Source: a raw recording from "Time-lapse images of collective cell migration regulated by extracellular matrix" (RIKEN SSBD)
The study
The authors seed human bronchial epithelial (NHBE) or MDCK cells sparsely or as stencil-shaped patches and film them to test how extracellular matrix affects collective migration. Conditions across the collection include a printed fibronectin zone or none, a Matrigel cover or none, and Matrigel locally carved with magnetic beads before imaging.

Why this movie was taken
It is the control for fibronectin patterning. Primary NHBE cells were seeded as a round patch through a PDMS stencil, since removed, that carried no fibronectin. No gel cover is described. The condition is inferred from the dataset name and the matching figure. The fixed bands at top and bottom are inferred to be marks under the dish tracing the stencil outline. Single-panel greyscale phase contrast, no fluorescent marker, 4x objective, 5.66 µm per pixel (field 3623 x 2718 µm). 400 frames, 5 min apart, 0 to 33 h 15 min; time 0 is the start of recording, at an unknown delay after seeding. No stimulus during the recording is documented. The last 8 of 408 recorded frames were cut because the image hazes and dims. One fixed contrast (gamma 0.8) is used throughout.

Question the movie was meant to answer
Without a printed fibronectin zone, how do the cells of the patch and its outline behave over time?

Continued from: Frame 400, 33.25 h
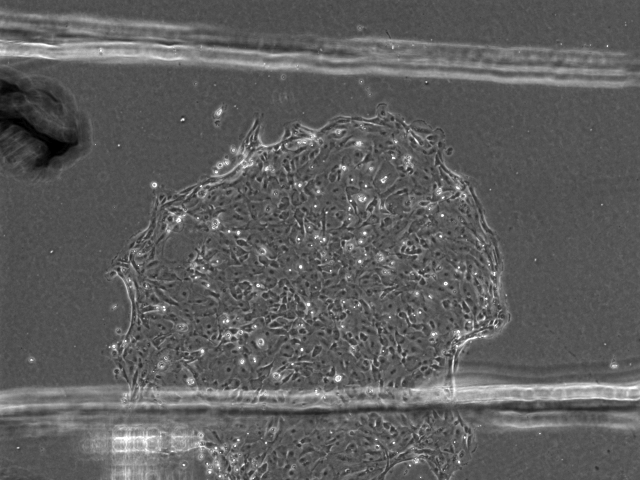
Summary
Bronchial epithelial cells pull on one another through junctions while gripping the substrate, and the balance between the two sets the island's outline and position. The roughly 1.1 mm island first sealed its hole and evened its rim (0–2.25 h). From about 1–2 h its cells began streaming toward the lower hole-side flank, reaching nearly 50 µm/h, and the whole island shifted by about 220 µm by 8–9 h. The upper and far rims trailed inward while the lower flank advanced; area fell only about a tenth from its 3 h peak, so displacement outweighed contraction. The trailing upper far shoulder tore by 5.17 h, leaving adherent cells behind, so junctions there failed before substrate grip.

Between about 7 and 8.25 h the drift stalled and spreading took over. Width passed its starting value before 10 h and reached about 1.3 mm at 13 h, as cells became flatter and longer; the sheet reabsorbed its stragglers by 16.4 h. Multicellular tongues and slender strands then formed between taut, concave margins. Some leaders lost hold and withdrew, while followers filled other arcs. Width reached 1.9 mm at 25.4 h, then slowed to about 2.2 mm at the end. Improving grip, perhaps on secreted matrix, probably drove spreading; flattening supplied area, and division's share is unknown.

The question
Partly answered. Without a printed fibronectin zone, the patch does not stay fixed or collapse: it shifts as a unit, tears locally, then spreads to about twice its width. Its outline changes from round (0 h) to flattened and cornered (by 6.42 h), broadly advancing but uneven (13.08 h), then lobed with strands (25.42 h) and finally broader with taut arcs and a nook (33.25 h). Printed fibronectin is therefore unnecessary for expansion. In the one high-density patterned movie of this collection, a patch of similar size gained nearly 50% in area within 6 h, while this one was slightly smaller than at its start. That fits reports that fibronectin, like collagens I and III, speeds spreading of primary bronchial cells (PMC13295410). The patterned patch also shifted bodily and shrank slightly between 6 and 10 h, so neither behaviour is peculiar to missing fibronectin. With one movie each and different seeding, the early delay cannot yet be assigned to the pattern. The band obscures part of the edge, the lower front leaves the field by 25.4 h, and time since seeding is unknown.

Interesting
1. The patch travels before it spreads (about 2–8 h). Nearly all cells move the same way, so the tear opens on the trailing side. The movement is clear; its cause is a guess: uneven adsorbed protein, earlier grip on one flank, or spontaneous shared polarity. Test with replicates, rotated dishes and traction force microscopy.

2. Drift turns into outward spreading without a documented stimulus (7–8.25 h), and stays lopsided: the upper rim, after retreating about 200 µm, ends only about 0.2 mm beyond its start, while the lower front gains over 0.7 mm. Cells may need hours to deposit laminin-332 or fibronectin, but slow protein adsorption or recovery from seeding could do the same. Test by staining matrix over time, blocking secretion or integrins, and reseeding on decellularised deposits.

3. A smooth patch persists behind an intact rim band from about 22–24 h, although smaller holes elsewhere seal within hours. It may be a gap held open by rim cells pulling faster than followers fill. I lean toward a gap, but its fine texture changes more over hours than open substrate does and its border blurs late, so an extremely thin cell is possible. Test with membrane and actin labels, then laser-cut the band and measure recoil.

